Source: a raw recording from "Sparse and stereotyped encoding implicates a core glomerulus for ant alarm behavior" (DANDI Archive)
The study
The authors image calcium across the antennal lobe, the first smell centre of the brain, in living clonal raider ants (Ooceraea biroi) given alarm pheromones, general odorants or paraffin oil as negative control. They ask how alarm pheromones are represented across glomeruli, and how alike this is between individuals.

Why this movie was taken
It is one of many recordings in the unilateral alarm pheromone set (subject ant2-m4-d21-y2022), a worker 92-99 days into adulthood. Olfactory sensory neurons express GCaMP6s (ObirOrco-QF2, 15xQUAS-GCaMP6s), brighter when calcium rises. The right antennal lobe was imaged by two-photon microscopy; 48% 4-methyl-3-heptanone was given from 2.3 to 7.3 s. 40 volumes, about 1.2 s apart, 0 to 47.18 s; 0.385 µm per pixel; up is lateral, right anterior, though the picture may be rotated or mirrored. Left: fluorescence, maximum projection of 8 of 33 planes (35-140 µm deep), dim planes brightened. Right: largest dF/F among the planes against the first two volumes, black 0% or less, white +150%; falls are hidden. Sideways movement was corrected; depth drift or tissue movement can give speckle, patches or bright edges. Depth is lost in projection.

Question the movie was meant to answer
Does fluorescence in the antennal lobe change around the odour stimulus and, if so, where, when and for how long?

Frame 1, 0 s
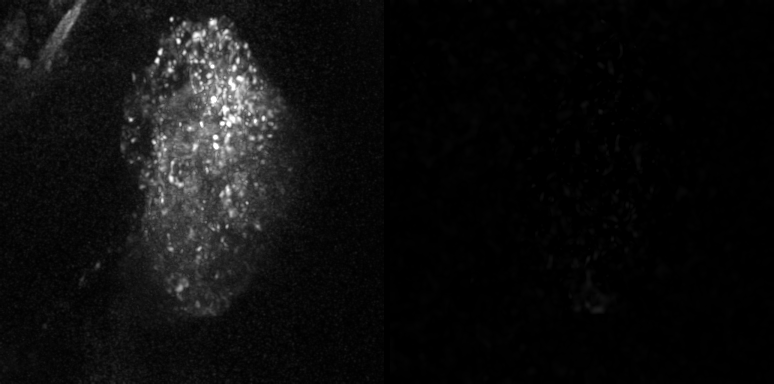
The right antennal lobe is at rest, before any odour has been given. What glows is the incoming wiring: GCaMP6s sits in olfactory sensory neurons that express Orco, the co-receptor that pairs with odorant receptors to form odour-gated cation channels. Their cell bodies lie in the antenna, and their axons end in the lobe's glomeruli. In other insects, and probably here, neurons sharing a receptor converge on one glomerulus, so an odour becomes a spatial pattern of active glomeruli, which projection neurons read and local interneurons adjust. Binding depolarises the neuron, spikes reach the terminals, and calcium enters to drive transmitter release; GCaMP6s reports that calcium.

The test is which glomeruli, if any, respond to 4-methyl-3-heptanone, an alarm pheromone, from 2.3 s.

The lobe shows diffuse resting fluorescence studded with bright puncta, densest toward one end. These are probably axon swellings or reporter-rich clumps, and their brightness reflects reporter amount as well as calcium, so it does not mark activity. The dF/F map is almost dark, with only faint specks and a weak patch at the opposite end. Because this volume is part of its own baseline, near-zero change is expected, and the specks most likely reflect noise or slight movement.

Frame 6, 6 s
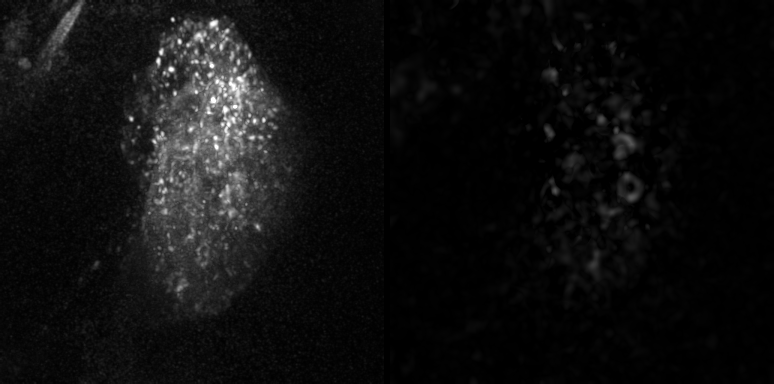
Calcium is probably beginning to rise in the sensory axon terminals of a few glomeruli. At 6 s, with 4-methyl-3-heptanone still flowing, a glomerulus-sized ring and an arc-shaped patch beside it stand out midway along the lobe, both at roughly +25 to 30%. The ring was absent one volume earlier and the arc barely hinted at, although the odour began at 2.3 s. Delivery to the antenna and the slow volume rate may account for that lag.

The ring shape fits known insect anatomy: in honeybees, sensory axon branches are mainly restricted to the outer regions of individual glomeruli (PMC4148592). The core is then richer in projection and local neuron processes, which carry no reporter here.

The rise is modest, well below the top of the scale, and most of the lobe shows only faint mottling. That mottling grew gradually from about 2 s and also touches tissue outside the lobe, so it is probably partly drift. Drift could also produce a bright rim, so whether the ring persists and then fades is the test.

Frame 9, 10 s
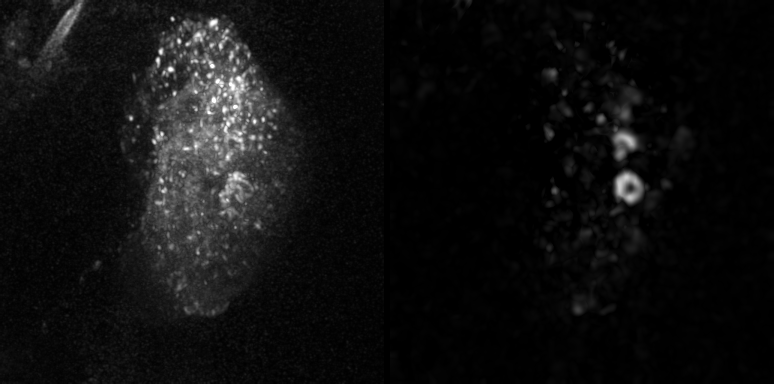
Sensory axon terminals in at least two neighbouring sites are now clearly loaded with calcium, so the response suspected at 6 s looks real. The ring brightens at each volume to roughly +90%, more at its brightest rim, and its glomerulus now stands out in the raw fluorescence too. The arc beside it rises slightly sooner, is already near +60% by 7 s, then levels off near +75%. A smaller knot on the arc's ring-facing side rises together with it from 6 s, so arc and knot may belong to one glomerulus. All keep their place while the surrounding mottling does not grow with them, which argues against drift as the main cause.

The ring keeps climbing after odour delivery ended at 7.3 s. Lingering pheromone in the air or antenna, continued firing, slow calcium clearance and GCaMP6s's slow kinetics could each contribute. The arc's earlier levelling may mean its neurons carry a different receptor or adapt sooner, though movement could distort its time course.

Most of the lobe shows no comparable rise, so the pheromone's input appears sparse, as reported for this species (PMC11265976). A weak patch at the lobe's far edge is probably movement.

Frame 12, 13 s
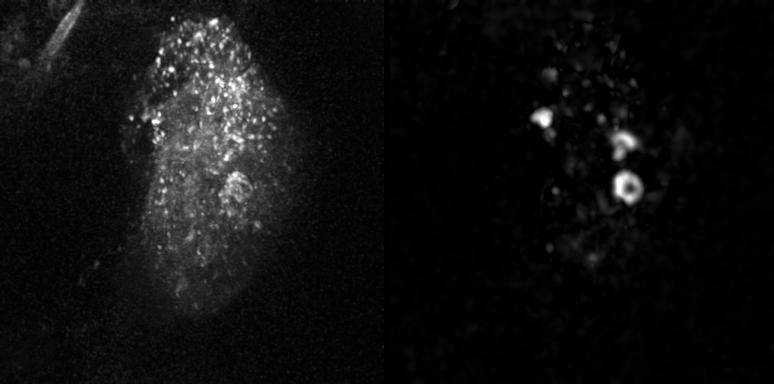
Calcium stays high in the sensory terminals of the ring and arc glomeruli almost 6 s after delivery ended. The ring settles at about +100%, with parts of its rim now near the top of the scale, while the arc creeps up to just over +90%. Neither has begun to decay. Over so many seconds GCaMP6s kinetics alone are an unlikely explanation, so pheromone lingering at the antenna or continued firing probably sustains calcium entry.

A third, compact signal appears at the lobe's opposite margin, absent at 11 s but strong at 12 s and brighter at 13 s. A small cluster of puncta and a patch beside them brighten in place in the raw image, while the puncta around them hold their positions and the rest of the lobe does not change. That looks more like a sudden calcium rise in a few axons than a general shift of the tissue, although a local shift is not excluded. Starting in one step nearly 5 s after delivery ended, unlike the gradual rise of ring and arc, it may be spontaneous rather than driven by the pheromone. A smooth decay would favour calcium.

The weak patch at the lobe's far end has gone, supporting movement as its cause. Elsewhere the terminals remain largely unresponsive.

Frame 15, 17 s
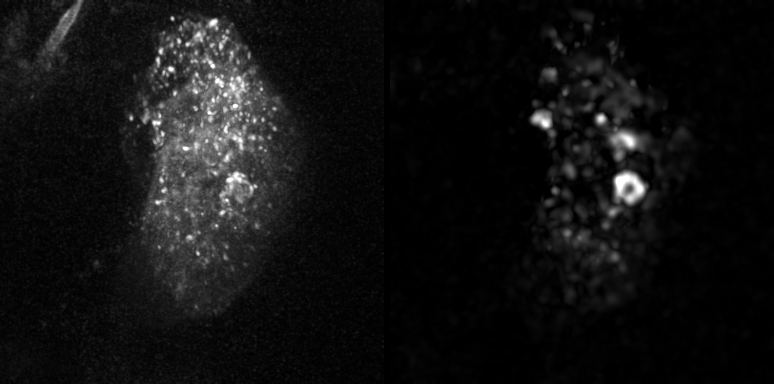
The sensory terminals of the ring and arc glomeruli still hold high calcium almost 10 s after odour delivery ended. The ring stays strong throughout and reaches its broadest, brightest rim at 17 s, around its dark core; the arc remains roughly level. Such persistence suggests that lingering pheromone or prolonged firing keeps supplying calcium, rather than a brief pulse being slowly cleared.

The third signal, at the opposite margin, holds through 15 s and then weakens somewhat by 17 s. Lasting several volumes makes a momentary flicker unlikely, but a stable shift in depth could do the same, so it remains unresolved.

Faint speckle was low at 15 s, then spread across most of the lobe by 17 s, along with a new bright spot near the arc. So sudden and scattered a change, long after the odour, is more probably tissue moving in depth than many glomeruli being recruited. It could also inflate the ring's last increase, since the raw texture of that glomerulus changes too.

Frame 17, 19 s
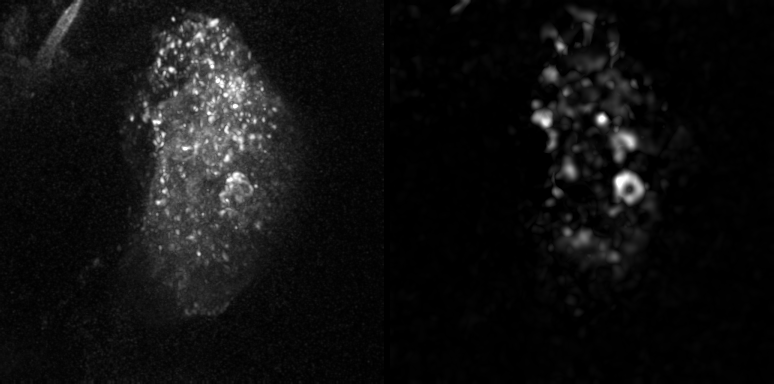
The sensory terminals of the ring glomerulus still hold high calcium about 12 s after delivery ended, at nearly +100% around the dark core. That is about a fifth below 17 s but close to the level of 11 to 16 s, so the shift at 17 s probably inflated that maximum and the calcium itself is barely off its plateau. The arc steps down by a similar fraction at 18 s and then holds near +85%. Because ring and arc fall together from a volume in which the tissue moved, there is no sign yet that the arc's neurons adapt sooner.

Movement is now better supported. Streaky, edge-like signals sharpen at the puncta-rich end, and by 19 s a faint one marks the bright strip outside the lobe, which shows no sign of being olfactory terminals. The compact spot near the arc brightens by 19 s; it is much smaller than the ring and could be a single punctum moving into view, as could a new patch inside the opposite margin. I would not count either as a responding glomerulus.

The third signal persists a little below its early peak, with a fainter tail along the margin. The tail may be shifted tissue; the signal itself stays steady while the movement-related spots grow, so it is still unresolved.

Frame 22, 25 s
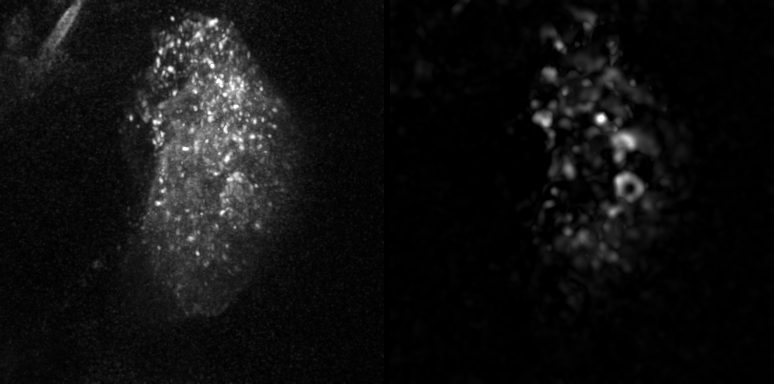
Calcium is now draining from the sensory terminals of the ring glomerulus. Its rim dims and thins over successive volumes, from nearly +100% at 19 s to about +60% at 25 s, fading in the raw fluorescence too, while its place and dark core stay the same. This gradual fall suits a real calcium response better than a lasting shift in depth. It is still elevated about 18 s after delivery ended, so the drive from the antenna is probably tapering as pheromone clears or firing adapts, while pumps remove calcium from the terminals.

The arc does not fall with it: it fluctuates around +85 to 95%, with a variable faint extension toward the lobe's edge. The arc's neurons are therefore not the first to lose calcium, unless movement is propping up its signal.

The third signal fades slowly, much as the ring does, which favours calcium there, but whether the pheromone caused it stays open. The compact spot remains bright and the background speckle persists, as expected if tissue has settled at a slightly different depth.

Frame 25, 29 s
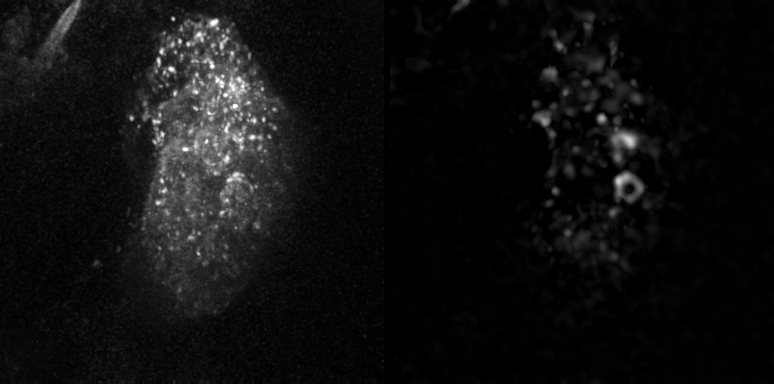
The sensory terminals of the ring glomerulus still hold raised calcium about 22 s after delivery ended, at roughly half of their plateau. The rim rebounds briefly at 27 s, then dims again to just over +50% by 29 s around an unchanged dark core. Apart from that wobble, the decline continues at the slow pace seen before, as expected if residual pheromone or a low rate of prolonged firing keeps supplying calcium while pumps remove it. The arc dips at 27 to 28 s but is back above +80% at 29 s, with its faint extension still variable, so its terminals show no steady loss.

The doubtful signals behave differently from one another. The compact spot stays intense through 28 s, then drops sharply at 29 s together with the patch inside the opposite margin and some of the scattered speckle. Such a joint, abrupt change, while ring and arc hold, suggests a small shift in depth and strengthens the case against counting them as responding glomeruli. The third signal also dims at 29 s; this could be part of its own slow fade or of the same shift.

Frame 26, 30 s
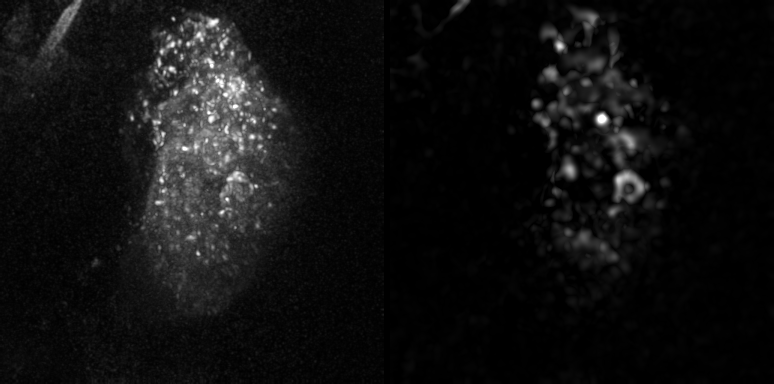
The ring glomerulus's sensory terminals still hold raised calcium about 23 s after delivery ended. The rim looks somewhat brighter than at 29 s and a faint signal enters its core, but the tissue moves in this same volume, so I would not read it as fresh calcium entry.

Most of the other changes also look like tissue movement. Within one volume the compact spot rebounds from its sharp drop to the top of the scale, and a patch inside the opposite margin brightens. Streaks sharpen at the puncta-rich end, and the bright strip outside the lobe gains an edge signal. Changes on and off the lobe in the same volume are better explained by a small depth shift than by a fresh burst of firing, with no new odour given.

The arc dims noticeably and narrows, from over +80% to about +65%. Its terminals may be losing calcium, but a fall coinciding with this shift cannot be taken as decay unless it continues. The third signal keeps weakening rather than rebounding with the compact spot, so a slow loss of calcium remains possible there.

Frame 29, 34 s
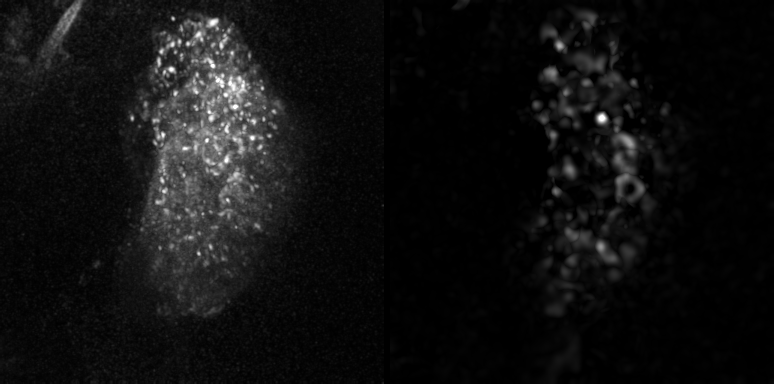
The sensory terminals of the ring glomerulus are probably losing calcium again, about 26 s after delivery ended. The rim holds near +60% through 31 s, then thins and dims at 33 s and again at 34 s, to below +40%, around the same dark core. This would fit pheromone drive falling below the rate at which pumps clear calcium.

The last step is uncertain, because the tissue appears to shift at 34 s. Several patches appear together at the lobe's far end, along with a faint one just beyond it, and the raw texture changes there and around the ring. With no new odour, movement in depth explains this better than newly recruited glomeruli.

The arc now joins the decline. It recovers only slightly at 31 s, then falls to about +55% at 33 and 34 s, roughly a third below its level of 18 to 25 s. A fall that outlasts the 30 s shift makes calcium loss from its terminals more plausible, though movement still blurs its timing. The knot between arc and ring stays near +40%. The patch inside the opposite margin that brightened at 30 s fades by 34 s, as does the third signal.

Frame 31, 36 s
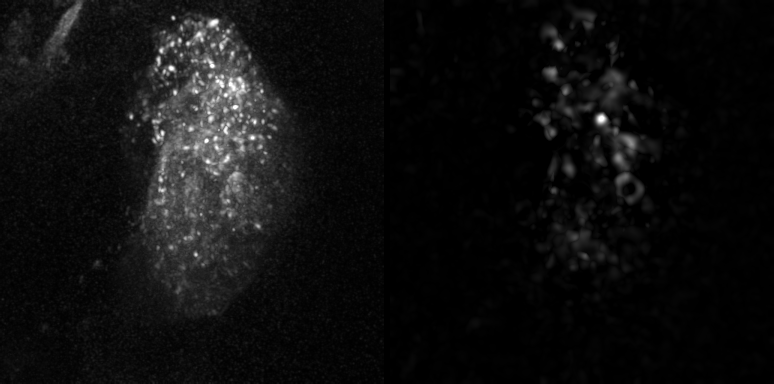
The sensory terminals of the ring glomerulus still hold raised calcium about 28 to 29 s after delivery ended, at about +25%, a third less than at 34 s. At 35 s the rim breaks up on one side and a small patch appears just beyond it, but by 36 s the closed ring with its dark core is back. Calcium leaving and re-entering only one side of a glomerulus within a volume or two is unlikely, so the break is probably tissue movement; an edge signal on the strip outside the lobe at 35 s supports this. The underlying calcium is probably declining slowly, with some drive from the antenna remaining.

The far-end patches seen at 34 s are mostly gone by 36 s, which strengthens the case that they were movement rather than late-recruited glomeruli. The arc stays near +50%, about half of its plateau, with a changing outline and a faint extension toward the lobe's edge. Its terminals have probably lost calcium too, but movement prevents a precise rate. The compact spot stays bright.

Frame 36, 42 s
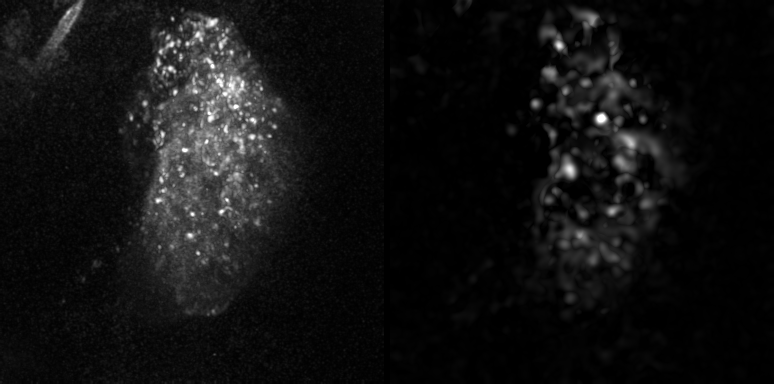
The sensory terminals of the ring glomerulus are probably still losing calcium slowly, about 35 s after delivery ended. The rim stays closed around its dark core through 40 s, is a little fainter by 41 s, and is thin and dim at 42 s, near +20%. That suits residual pheromone drive tapering while pumps clear calcium, but the last step cannot be measured cleanly.

At 42 s the tissue makes its largest shift so far. Patches brighten at once across most of the lobe, a curved streak spreads from the arc along the lobe's edge, and the raw puncta change and the ring glomerulus blurs into its surroundings. With no new odour, depth movement explains this better than a late lobe-wide burst. The compact spot's dip at 38 s and rebound also look like movement, as do edge signals on the outside strip from 39 s.

The arc climbs from about +50% at 39 s to about +75% at 42 s, still below its plateau. A rise in step with the shift, long after the odour, is probably movement on top of a signal that had already fallen by about half, so it is not evidence that its terminals kept their calcium. The third signal has almost gone.

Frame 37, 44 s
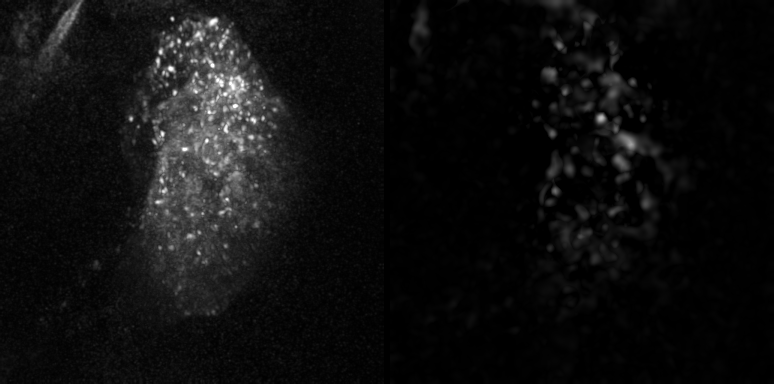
The ring glomerulus no longer gives a readable calcium signal. Its thin, closed rim at 42 s is reduced to a few faint fragments by 44 s, about 37 s after delivery ended. Its sensory terminals had been losing calcium slowly, so some of this may be further clearance. But a rim breaking up within a volume or two, after such a gradual decline, more probably means that the tissue has moved in depth. I would not take it as a return to rest.

The movement is plain elsewhere: tissue beside the bright strip outside the lobe brightens, the raw puncta rearrange, and many patches from 42 s fade together, including the strong one near the opposite margin. That rapid fading strengthens the case that they were not newly recruited glomeruli.

The arc and the patch between it and the ring persist but dim, and the arc's curved streak shrinks. Residual calcium in the arc's terminals is possible, but movement prevents a clean reading.

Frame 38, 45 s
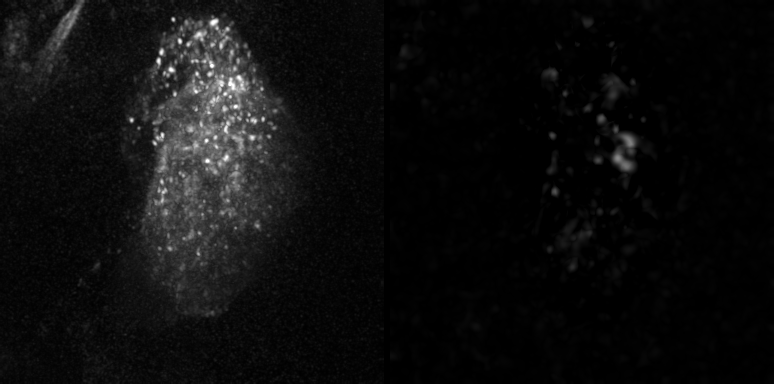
The sensory terminals of the arc glomerulus probably still hold some calcium about 38 s after delivery ended. The arc regains a compact, curved outline and its streak toward the lobe's edge nearly disappears, while the patch between it and the ring brightens into two joined lobes. Arc and patch now border a small dark gap, so they may be parts of one glomerulus's shell, though so quick a change of shape must owe something to movement.

Across the rest of the lobe most scattered patches fade together, the compact spot dims and the signal beside the outside strip weakens, as if the tissue has settled back nearer its baseline depth. That makes the 42 to 44 s patches still less likely to be recruited glomeruli.

The ring does not return with this settling. I leaned on movement at 44 s, but its continued absence makes real calcium clearance from its terminals more plausible, though a remaining depth offset could still hide it.

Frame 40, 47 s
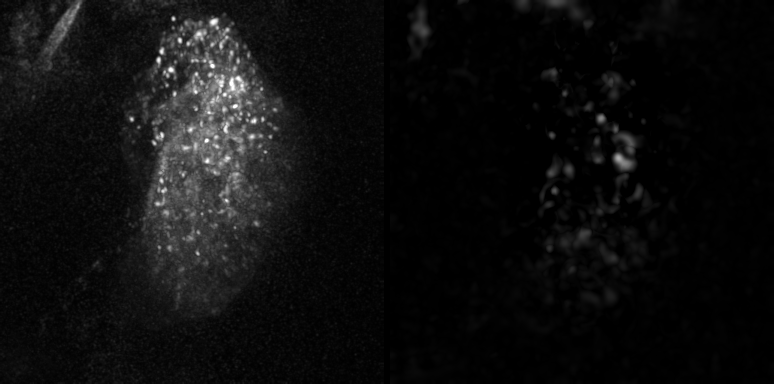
The arc glomerulus's sensory terminals may still hold some calcium at the end of the recording, about 40 s after delivery ended, but less than before, and the tissue is moving again. The arc dims by nearly a third from 45 s to about +30% at 47 s, its lowest level since 6 s and about a third of its plateau. The two-lobed patch beside it keeps its place around the dark gap and stays near +50%, so a full return to rest is not seen.

Thin curved fragments reappear beyond the patch, around where the ring glomerulus had been, at 46 s and more distinctly at 47 s, without closing into a rim. Signals beside the outside strip return in step, while patches along the opposite margin and mottling toward the far end spread by 47 s. With no new odour, a depth shift explains these better than renewed firing. The ring's absence at 45 s is therefore weaker evidence of calcium clearance than I suggested.

Overall, the best-supported response is sparse and prolonged. The ring rises from about 6 s, holds near +100% from 11 to 18 s and declines until about 42 s; the arc rises and later falls beside it, with more interference from movement. When calcium returned to rest cannot be determined.

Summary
Olfactory sensory neurons in the ant's antenna send axons to antennal lobe glomeruli, where spikes let calcium into the terminals and trigger transmitter release; GCaMP6s reports that calcium. At 0 s the terminals were at rest. While 48% 4-methyl-3-heptanone flowed (2.3 to 7.3 s), calcium began rising by about 6 s in one ring-shaped glomerulus and in an arc, with a small knot, beside it. The ring kept climbing after delivery ended, held near +100% from 11 to 18 s (a maximum at 17 s coincides with movement), fell to about half by 29 s and was thin and dim at 42 s. Lingering pheromone or prolonged firing probably sustained calcium entry while pumps removed it. The arc levelled near +90 to 95%, stayed high to about 29 s, was down to about half by 36 s and to about a third at the end, with a movement-related rebound at 42 s. Most of the lobe showed no comparable, stable rise. Scattered patches, which spread from 17 s and were most widespread at 42 s, probably reflect tissue moving in depth, and from 42 s this obscured the ring's return to rest.

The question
Mostly answered. Fluorescence does change around the stimulus. The ring glomerulus, midway along the lobe, is the clearest site: it appears at 6 s, is near its plateau by 11 s, still raised at 29 s and barely visible at 42 s, so the rise lasts at least about 30 s. The neighbouring arc is a second site from about 6 to 7 s. Another recording of this ant with the same odour shows ring, arc and knot again, with the same order and a similarly long decline. A compact signal at the opposite margin switches on within one volume at 12 s and fades smoothly until about 42 to 45 s. It does not follow the movement, so it may be real calcium, but it is absent from that repeat and so is not an established odour response. So few sites fit the sparse alarm pheromone code reported for this species, a median of 2 to 4 responding glomeruli among about 500 (PMC11265976). Movement still prevents a firm count and hides weak responses. No paraffin oil trial was compared, and in this ant 4-methyl-3-hexanol also activates the ring, so the ring does not respond to this pheromone alone.

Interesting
1. The ring's calcium outlasts delivery by over 30 s, possibly keeping the ant's alarm circuit engaged. I am fairly sure of the persistence, which recurs in the repeat, but not its cause. Measuring odour clearance at the antenna, recording sensory neuron spikes and giving shorter or weaker pulses would separate lingering pheromone from prolonged firing.

2. The rise surrounds a dark core (17 and 29 s), suggesting that responding sensory axons end in a glomerular shell, as in honeybees, where their branches keep mainly to the outer regions (PMC4148592). I am moderately sure, since the ring held its shape through its rise and slow fall, although the core could contain unlabelled or unresponsive axons. Single-plane imaging with a membrane label and a projection neuron marker would test this.

3. The arc reached half its plateau about 1 s before the ring, here and in the repeat. Its neurons might carry a receptor with higher sensitivity or faster adaptation, and arc and knot may be one glomerulus's shell. I am unsure, because the lead is shorter than one volume. The arc's slower decay here may be movement, since the two sites decay alike in the repeat. Faster imaging across concentrations, with volumetric motion correction and a calcium-insensitive reference label, would help.

